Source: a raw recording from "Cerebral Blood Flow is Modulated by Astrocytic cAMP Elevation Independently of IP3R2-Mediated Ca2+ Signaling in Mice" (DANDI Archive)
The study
Astrocytes wrap the brain's blood vessels. The authors ask whether raising astrocytic cAMP changes vessel diameter, and whether this needs calcium release through IP3R2. They express bPAC, a bacterial adenylyl cyclase that makes cAMP under blue light, in mouse cortical astrocytes by AAV, and image astrocyte cAMP, calcium or labelled plasma.

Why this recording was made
It is one of several cAMP recordings with a brief light pulse; it was not chosen for what it shows and may be uneventful. Male C57BL/6j mouse, 11 weeks, ketamine-xylazine anaesthesia; somatosensory cortex from above, one-photon macroscope. Left: Pink Flamindo fluorescence in astrocytes (brighter when cAMP rises); vessels are dark, single cells unresolved. Right: smoothed brightness change from the first 18 s, mid-grey none, black -4.0%, white +4.0%. A 25 ms blue pulse is expected at about 19 s, inferred from other recordings and not stored in the file. The clip is an excerpt, 0 to 119.2 s, 150 frames, 0.8 s apart, each averaging four raw frames (5 Hz). Scale not recorded. Motion and bleaching are uncorrected; blood volume, movement and bleaching also alter brightness.

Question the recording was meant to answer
Does astrocytic cAMP signal change around a 25 ms blue-light pulse, and if so when, where and in which direction?

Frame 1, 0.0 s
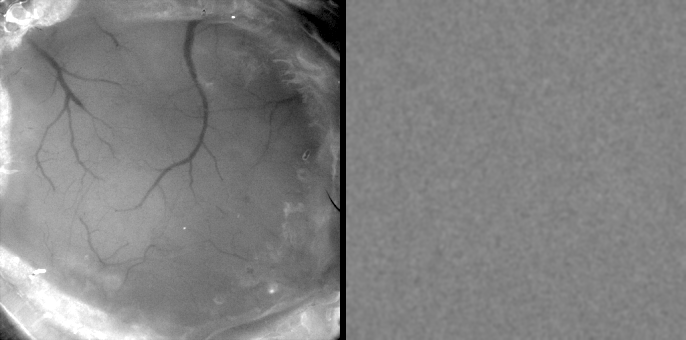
The astrocytes of the mouse somatosensory cortex form a near-continuous network whose endfeet wrap the vessels. Here they carry Pink Flamindo, which brightens as cAMP rises, and, going by the session name, bPAC. Normally, noradrenaline and other transmitters acting through Gs-coupled receptors drive astrocytic adenylyl cyclases, while phosphodiesterases break cAMP down. bPAC bypasses the receptors: blue light should make it convert ATP to cAMP, and its activity is known to outlast a flash by seconds, so even a 25 ms pulse could produce a slow rise. The wider study asks whether such a rise changes vessel diameter and whether that needs IP3R2 calcium release; this recording reports only the cAMP step.

The cortex is now in its anaesthetised, pre-pulse state. Branching surface vessels stand out dark because haemoglobin absorbs light and blood lacks the sensor, while the tissue between them gives a pooled astrocyte signal. That signal is stronger around the fine vessel branches in the lower-left cortex, probably reflecting uneven viral expression, depth or overlying blood, so it cannot be read as higher cAMP. The change map is evenly mid-grey apart from fine noise, also within the close-up, so no region departs noticeably from its own baseline.

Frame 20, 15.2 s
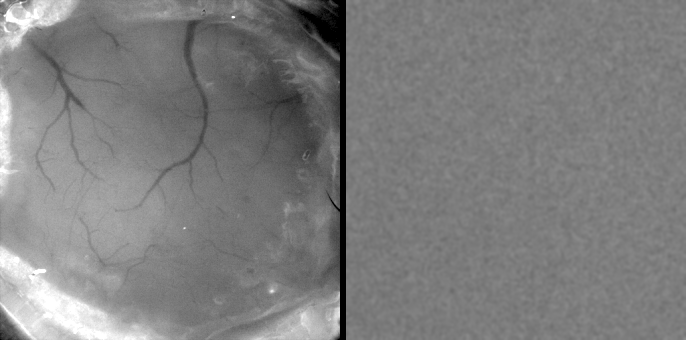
The astrocytes hold a steady pooled cAMP signal through the pre-pulse period, so synthesis by their own cyclases and breakdown by phosphodiesterases are probably close to balance under anaesthesia. No patch, wave or vessel-aligned band emerges from the noise in the change map. At most, the map becomes very slightly darker over the 15 s, a little more so in the lower-left cortex, and stays far short of the -4% limit. Such a slow, nearly uniform decline fits sensor bleaching at least as well as a small fall in cAMP or a rise in blood volume, and these frames cannot separate them.

The surface vessels keep their course and apparent width, with no visible dilation or constriction at this scale. The imaging light also provokes no obvious rise, which argues against strong ongoing bPAC activation, although constant low activity would be hidden in the baseline. A response to the expected pulse would have to stand out from this faint downward drift.

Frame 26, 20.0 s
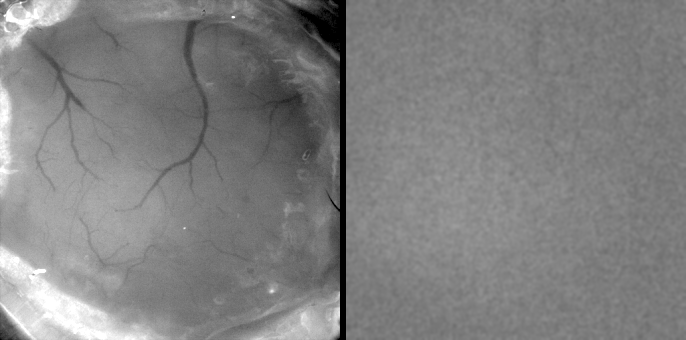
The cortical astrocytes have probably begun to accumulate cAMP, with bPAC turning ATP into cAMP after the expected pulse. Their signal stays at baseline through 18.4 s, lifts by about 0.2% at 19.2 s and by about 0.6% at 20.0 s in the left-central to lower-left cortex, where baseline fluorescence was also high. The right side hardly changes. A diffuse patch with no moving front suggests many astrocytes responding together where light or expression is strongest, rather than a spreading wave.

The first faint lift at 19.2 s is centred nearer the middle of the cortex than the patch at 20.0 s. It may therefore include a brief light effect: a related mApple-based sensor, R-GECO1, is photoactivated by blue light, and that state decays with a half-life of about 0.6 to 0.9 s (PMC3586699). In HeLa cells, blue light alone raised Pink Flamindo only a little (PMC5544736). Growth from 19.2 to 20.0 s favours cAMP synthesis, and further climbing would favour it more.

The upper trunk of the large central vessel shows as a faint dark line at 19.2 and 20.0 s, only about 0.1% deep. The tissue shows no measurable shift, so this is either the blood not sharing the tissue's brightening or slightly more blood absorption in the vessel. Any change in the trunk's width is about 1% at most, no more than its ordinary scatter.

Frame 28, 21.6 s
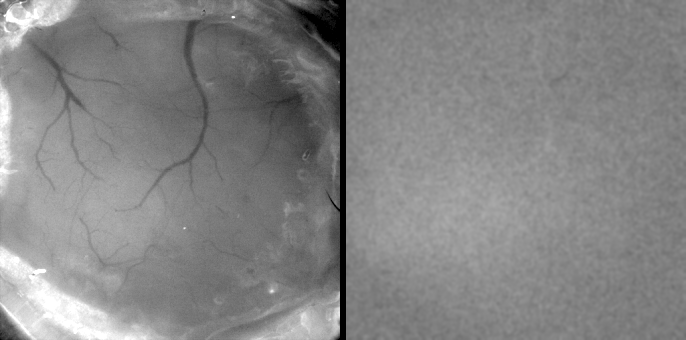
The astrocytes probably go on accumulating cAMP about 2 s after the expected pulse. Pink Flamindo climbs further in the left-central to lower-left cortex, to about 1% above its level just before the pulse, while the right-central cortex gains about a third as much, mostly in a jump at 21.6 s. Continued growth long after a 25 ms flash fits bPAC remaining active in the dark, where its activity decays with a time constant of about 10 s in frog oocytes (PMC8522238), and outpacing phosphodiesterases. It weakens a direct flash artefact, although falling blood absorption could still contribute.

The patch brightens in place with soft edges and no travelling front, so astrocytes there probably make cAMP in parallel, with light delivery and expression setting the gradient. The bright rim beyond the lower-left cortex barely changes, which argues against a uniform lamp change.

The dark line along the central vessel's trunk gives way to a faint light line at 21.6 s, at the same time as the jump on the right. The vessel therefore did not simply stay dark while tissue brightened around it. A small, slow swing in blood absorption is more likely, and could supply one or two tenths of a percent of the rise outside the patch. The trunk's width does not change measurably.

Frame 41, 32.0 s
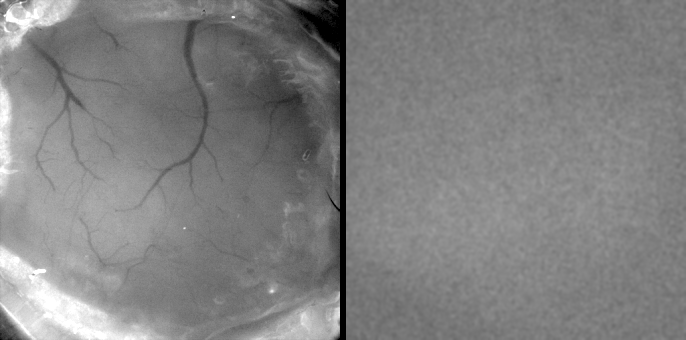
The astrocytes' cAMP response probably peaks about 4 to 6 s after the expected pulse, then subsides as breakdown overtakes synthesis. Pink Flamindo is brightest in the left-central to lower-left cortex at 23.2 to 24.8 s, about 1.2% above the pre-pulse average. It then falls, and at 32.0 s still stands at a little over half its peak when compared with the unresponsive rim. A fast rise and slower fall fit bPAC returning to its dark state while phosphodiesterases clear cAMP; the movie cannot separate these steps from the sensor's own kinetics.

The right-central cortex lags. Its smaller rise peaks near 26.4 s and is mostly held to 32.0 s, so the patch flattens into a broad band across the middle of the cortex. No front travels outward. The lag could mean that astrocytes given less light or bPAC built up and cleared cAMP more slowly, or that slowly falling blood absorption added to their signal; spread of cAMP between cells is a weaker guess.

The trunk of the central vessel looks faintly lighter than baseline around 22 to 24 s and faintly darker from about 26 to 32 s, by under 0.1%, while its width stays within about 1%. This slow swing looks like a small change in blood absorption and gives no support for an evoked dilation.

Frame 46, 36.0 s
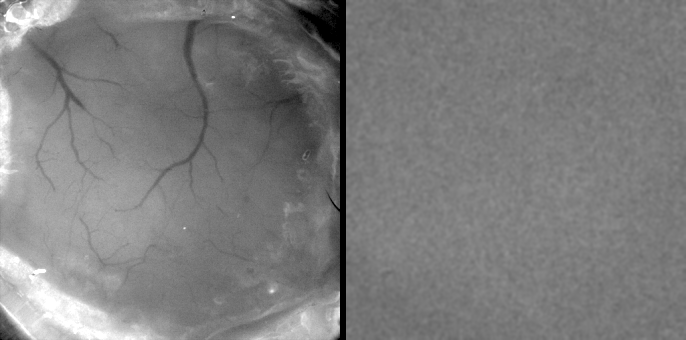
The astrocytes' cAMP probably continues back toward its resting level, with phosphodiesterases clearing what remains as bPAC returns to its dark state. The Pink Flamindo elevation shrinks gradually over these 4 s, and by 36.0 s, about 17 s after the expected pulse, the lower-left cortex is back at its pre-pulse brightness. Over the same time, however, the unresponsive rim has sunk below its own baseline. Compared with that rim, the cortex there is still about 0.4% higher, roughly a third of the peak, so the response is not over.

The remainder lies as a soft band from the lower-left into the right-central cortex, because the stronger left side has lost more than the right. The decline is smooth, without a second rise or a moving edge, so there is no sign that these astrocytes recruit their neighbours or sustain the signal themselves.

The slow darkening already seen before the pulse lowers the true reference, so brightness alone makes the recovery look faster than it is. The surface vessels show no clear diameter change and leave no matching dark lines in the change map.

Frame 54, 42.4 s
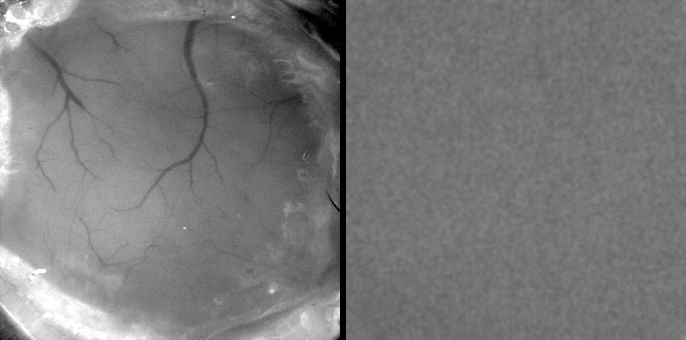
The astrocytes' evoked cAMP rise is nearly over about 23 s after the expected pulse. By 42.4 s most of the cortex lies below its pre-pulse brightness, by three or four tenths of a percent, with small frame-to-frame reversals such as a slightly brighter frame at 38.4 s. Underneath that general darkening a trace of the response remains: a band from the lower-left to the right-central cortex still sits about 0.2 to 0.3% above the unresponsive rim. Sensor and phosphodiesterases are therefore probably still finishing the return, and the end cannot be timed from brightness alone.

The darkening itself is broad and includes the rim, which lacks the response. That fits a slowly dimming lamp or general bleaching better than bPAC-expressing astrocytes driving their cAMP below rest. Protein kinase A activates long forms of phosphodiesterase 4 (PMC4346272), so a real undershoot is possible in principle, but it should follow the response patch, and here the patch is the less darkened part. The surface vessels show no clear widening and leave no dark bands in the change map, so nothing here specifically supports dilation.

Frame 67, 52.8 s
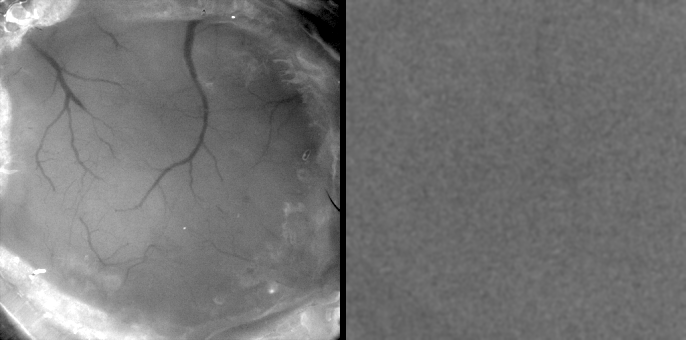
The cortical astrocytes show no second cAMP response from 23 to 34 s after the expected pulse. The last trace of the evoked rise in the lower-left to right-central cortex fades into its surroundings by about 45 s, so the response was probably a single transient of some 25 s, with no sign of lasting bPAC activity or a rebound.

Pooled Pink Flamindo meanwhile sinks further, from just under 0.4% below the pre-pulse level to somewhat more than 0.6%, lowest at 52.8 s. The decline spreads across the whole cortex, and the rim, which took no part in the evoked response, has fallen by about as much since the start of the movie. A slowly dimming lamp therefore explains it at least as well as sensor bleaching. A cortex-wide rise in blood volume or a modest fall in resting cAMP could add to it, but neither is needed. The faint dark trace along the upper trunk of the large central vessel at 52.8 s is close to the noise. The surface vessels keep their width to within about 1%, so this is not evidence of dilation.

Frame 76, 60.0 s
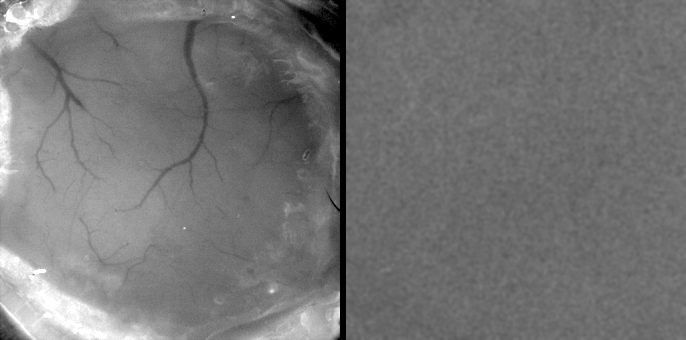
The cortical astrocytes show no new cAMP response from about 35 to 41 s after the expected pulse, which supports a single transient that has ended. Pooled Pink Flamindo stays roughly half a percent or a little more below its pre-pulse level. It lightens slightly at 54.4 to 55.2 s and darkens again by 59.2 to 60.0 s, with no net change beyond this flicker and no return of the lower-left response patch.

Bleaching cannot reverse within a second or two, so something else rides on the slow decline. Small cortex-wide swings in blood volume or oxygenation, which are common in anaesthetised cortex, or lamp fluctuation are likelier than astrocytes making and clearing cAMP in step everywhere. The extra dip at 52.8 s was therefore probably partly such a fluctuation.

The faint trace along the central vessel's trunk does not persist, and the surface vessels keep their apparent width, so there is still no sign of dilation.

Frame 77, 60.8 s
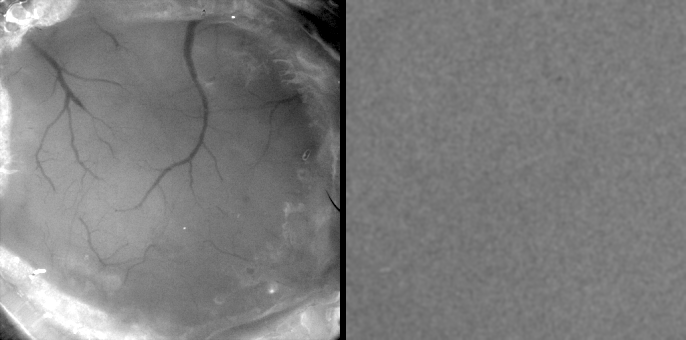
The cortical astrocytes probably did not make new cAMP here, although the pooled signal jumps by 0.4% within one 0.8 s frame, returning most of the way to its pre-pulse level. The lift is nearly equal over the whole field: the cortex on both sides, the bright bone-like rim and even the dark edge outside the brain all gain about the same fraction. It has no patch in the left-central to lower-left cortex, where the evoked response was strongest. bPAC-driven synthesis built up over several seconds with its own gradient, and a change in blood volume should spare the rim, so a step in the lamp or detector explains this much better. The surface vessels keep their course and width.

A step of this kind is added on top of the slow decline, so it does not show that the decline itself was reversible, nor that cAMP has recovered. The evoked transient remains distinct because of its slower build-up, its localised shape and its absence from the rim.

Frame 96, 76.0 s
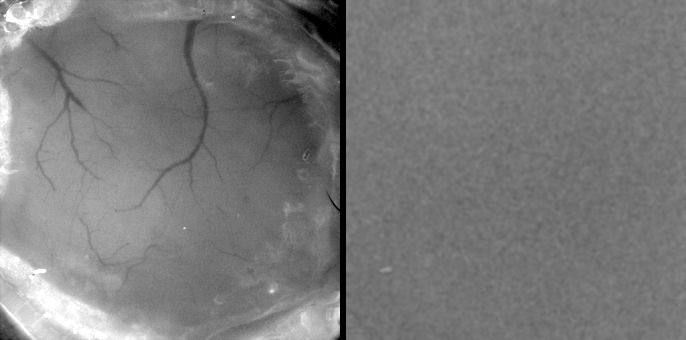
The cortical astrocytes show no new cAMP response from about 42 to 57 s after the expected pulse, so any evoked cAMP has probably been cleared, or has fallen below what this pooled signal can detect. The whole-field lift at 60.8 s is sustained. Pooled Pink Flamindo wavers between about 0.15 and 0.4% below its pre-pulse level and ends at 76.0 s about 0.3% below it, well above the level before the lift. An abrupt step that then holds, shared by the rim, fits a lasting change in lamp or detector rather than a bout of cAMP synthesis, which should have decayed as the evoked response did.

The lower-left response patch does not return, and no wave or vessel-aligned band appears. The right-central cortex darkens by about a quarter of a percent from 74.4 to 76.0 s while the upper-left hardly changes, so a small local change in blood absorption may ride on the steadier lamp level. The small bright streak near the lower-left rim marks a fixed bright spot and has been strengthening slowly. A spot that dims less than its surroundings, or a minute tissue shift, would produce it; a responding astrocyte is not needed. The surface vessels keep their apparent width.

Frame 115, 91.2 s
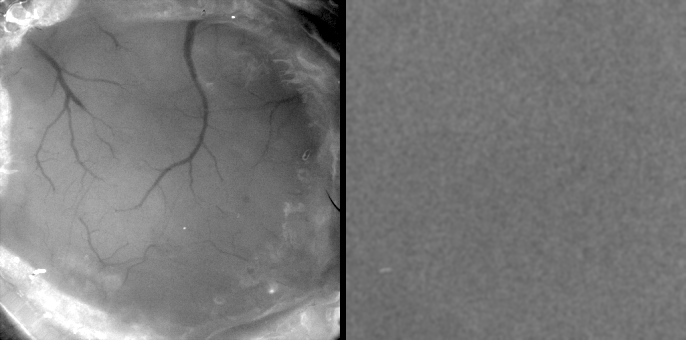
The cortical astrocytes show no new cAMP response from about 57 to 72 s after the expected pulse, so the absence of a second rise now covers a period longer than the whole transient. Pooled Pink Flamindo stays about 0.25 to 0.45% below its pre-pulse level, slightly lighter around 80.8 s and darker by 88.0 s, all within the earlier flicker. The former response patch in the left-central to lower-left cortex does not reappear.

The signal drifts down by only about a tenth of a percent over these 15 s, in the cortex and the rim alike. That fits slow bleaching or a slowly dimming lamp, with small swings in blood absorption on top. A slightly lower resting cAMP remains possible but is not needed to explain it.

The streak at the fixed bright spot persists throughout at about the same strength, so it gives no sign that the tissue shifted and came back. The surface vessels keep their apparent width, and no lasting vessel-shaped band appears.

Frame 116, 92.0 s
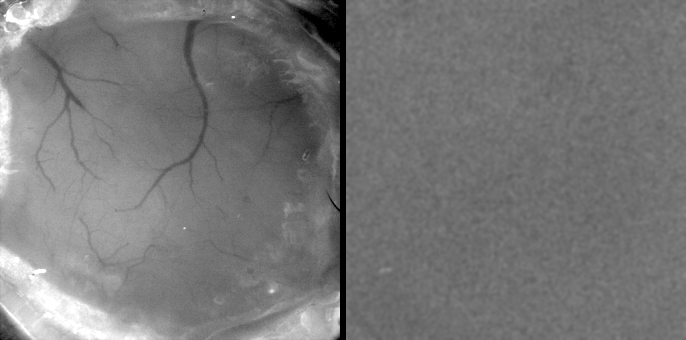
The cortical astrocytes show no new cAMP response at 92.0 s, about 73 s after the expected pulse. Pooled Pink Flamindo is at most very slightly darker than one frame earlier, by about a tenth of a percent in the upper-right and right-central cortex, where the evoked response had been weak. That shift is no larger than the earlier frame-to-frame flicker, so it is not evidence that astrocytes there are lowering their cAMP; a small change in blood absorption would be enough to explain it.

The former response patch in the left-central to lower-left cortex stays absent, which still fits a single transient whose cAMP has been cleared or has fallen below detection. The main vessels keep their width, and no matching dark lines appear in the change map, so nothing suggests dilation.

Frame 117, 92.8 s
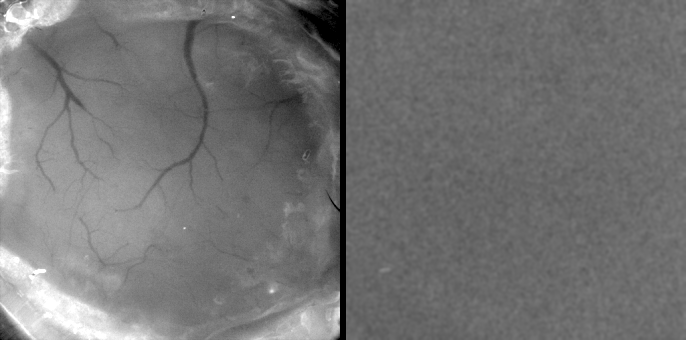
The cortical astrocytes show no new cAMP response at 92.8 s, about 74 s after the expected pulse. Pooled Pink Flamindo drops by about 0.2% within one frame, and the drop covers the whole field. It is somewhat deeper on the left than on the right, but the bright rim beyond the cortex falls just as far as the cortex beside it. Astrocytes clearing cAMP could not darken the rim, and they would follow the shape of the response patch; the evoked transient also took many seconds to fade. More light absorption by blood should likewise spare the rim. A step down in lamp or detector, the reverse of the lift at 60.8 s though smaller and less even, is therefore the likeliest cause.

The slight darkening in the upper-right cortex at 92.0 s was much smaller and did not involve the rim to the same degree, so the two need not share a cause. The surface vessels keep their apparent width and no vessel-shaped band appears, so nothing indicates dilation.

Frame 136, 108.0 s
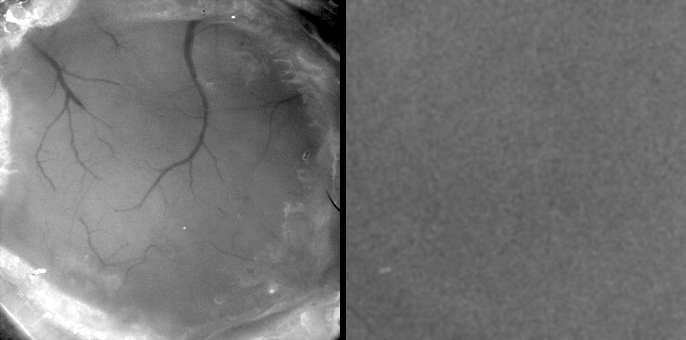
The cortical astrocytes show no new cAMP response from about 74 to 89 s after the expected pulse, and the former response patch in the left-central to lower-left cortex does not return. The drop at 92.8 s is sustained: pooled Pink Flamindo stays about 0.6 to 0.8% below its pre-pulse level over the field, and close to 0.9% below in the lower-left cortex, with the rim equally low. Its faint light and dark areas shift from frame to frame without building up, so nothing points to a local change in cAMP synthesis or breakdown. A held step shared by the rim supports an instrumental change rather than astrocytes lowering their cAMP.

At 108.0 s a very faint light trace lies along the large central vessel near its bend, under 0.1% above its surroundings, and a similar one follows an upper-left branch. The tissue shows no measurable sideways shift and the vessel keeps its width to within about 1%. Tissue dimming slightly more than the vessel, or a small swing toward less blood absorption, is therefore more likely than movement, and this is not evidence of constriction.

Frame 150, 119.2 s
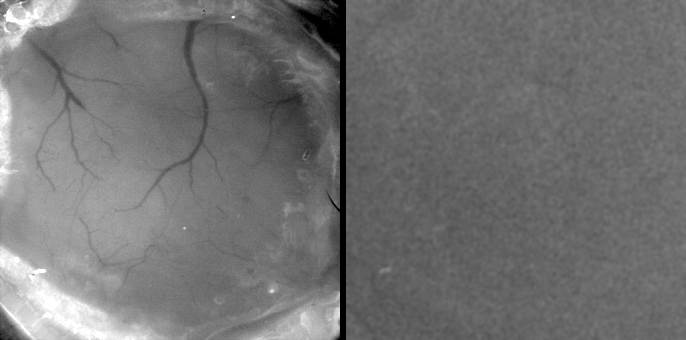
The cortical astrocytes show no new cAMP response from about 89 to 100 s after the expected pulse, so the recording ends with one small transient and no detectable return. Pooled Pink Flamindo lies about 0.7 to 0.85% below its pre-pulse level, and about 1% below in the lower-left cortex and the rim beside it. The upper-right cortex looks marginally lighter at 119.2 s, but this is no larger than the earlier flicker and does not follow the response patch. The faint light trace along the central vessel persists at under 0.1%, while the vessel's width stays within about 1%. Tissue dimming slightly more than the vessel would explain it, so neither constriction nor dilation is supported.

Over the whole movie, the signal rises from about 19 s, peaks at about 1.2% at 23 to 25 s, is half gone by about 31 to 33 s and has merged with its surroundings by about 45 s, which fits brief bPAC synthesis followed by phosphodiesterase clearance. The later whole-field steps were instrumental. Without a sensor-only control or a recorded pulse time, some contribution from photoactivation of the sensor or a change in blood absorption cannot be excluded.

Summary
Astrocytes make cAMP with adenylyl cyclases and clear it mainly with phosphodiesterases; bPAC adds a light-driven source that bypasses their receptors. Through 18.4 s, the anaesthetised cortex showed only a faint darkening of Pink Flamindo. The signal lifted at 19.2 s, climbed over several frames in the left-central to lower-left cortex, and peaked at about 1.2% above baseline at 23.2 to 24.8 s. The right-central cortex rose about half as much and peaked some 2 s later. Compared with the unresponsive rim, the response was half gone by about 31 to 33 s and had merged with its surroundings by about 45 s. This fits bPAC synthesis continuing briefly after the flash, then clearance overtaking it, with no travelling wave.

The whole field also sank slowly, stepped up by 0.4% at 60.8 s and stayed up, then stepped down by 0.2 to 0.3% at 92.8 s and stayed down, ending about 0.8% below baseline. The rim shared the drift and both steps, so lamp or detector changes, with some bleaching, explain them better than cAMP does. No second response appeared by 119.2 s, and the central vessel kept its width to within about 1%.

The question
Largely yes for this trial. Pooled Pink Flamindo rises around the expected pulse, which reports increased astrocytic cAMP if the change comes from the sensor's response to cAMP. The rise begins at 19.2 s, is clear at 20.0 to 21.6 s, peaks at 23.2 to 24.8 s and fades until about 45 s. It is strongest in the left-central to lower-left cortex and weakest on the far right. The later level below baseline is not convincing evidence of a cAMP fall.

The change is small, but about three times the later steps and unlike them in being local and gradual. Four other 25 ms recordings from the study, one from the same animal, first lift at the same time, once steady bleaching is allowed for where it is strong. This supports the inferred pulse time. All carry bPAC, so sensor photoactivation or altered blood absorption remains possible. In HeLa cells blue light alone raised Pink Flamindo little (PMC5544736), and photoactivation of the related sensor R-GECO1 decays within about a second (PMC3586699), so photoactivation is an unlikely source of most of this slow rise.

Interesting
1. The response is uneven even after normalisation to baseline. Brighter sensor expression alone should not enlarge a fractional change, so astrocytes there may have more bPAC, receive more blue light, or contribute more signal relative to background. A central to lower patch also recurs in other recordings, which hints at a common light or injection position. I am fairly sure of the pattern and unsure of the cause. Mapping bPAC and sensor histologically and measuring the light profile would test this.

2. The signal climbs for about 5 s, halves over roughly the next 7 to 9 s and takes about 20 s to vanish, while the right side lags. The fall could reflect bPAC's dark decay (time constant about 10 s in oocytes, PMC8522238), phosphodiesterase activity or sensor unbinding. The lag could reflect slower cAMP kinetics or blood absorption. I am fairly sure of the asymmetry and less sure of the lag. Phosphodiesterase inhibition and varied pulse lengths, with sensor-only controls and reflectance imaging, would help separate these.

3. The steps at 60.8 and 92.8 s span cortex, rim and the dark edge outside the brain, so they are probably instrumental; I am fairly sure of this. They show that a rim reference is needed before reading a slow fall as cAMP. A lamp monitor would settle it.

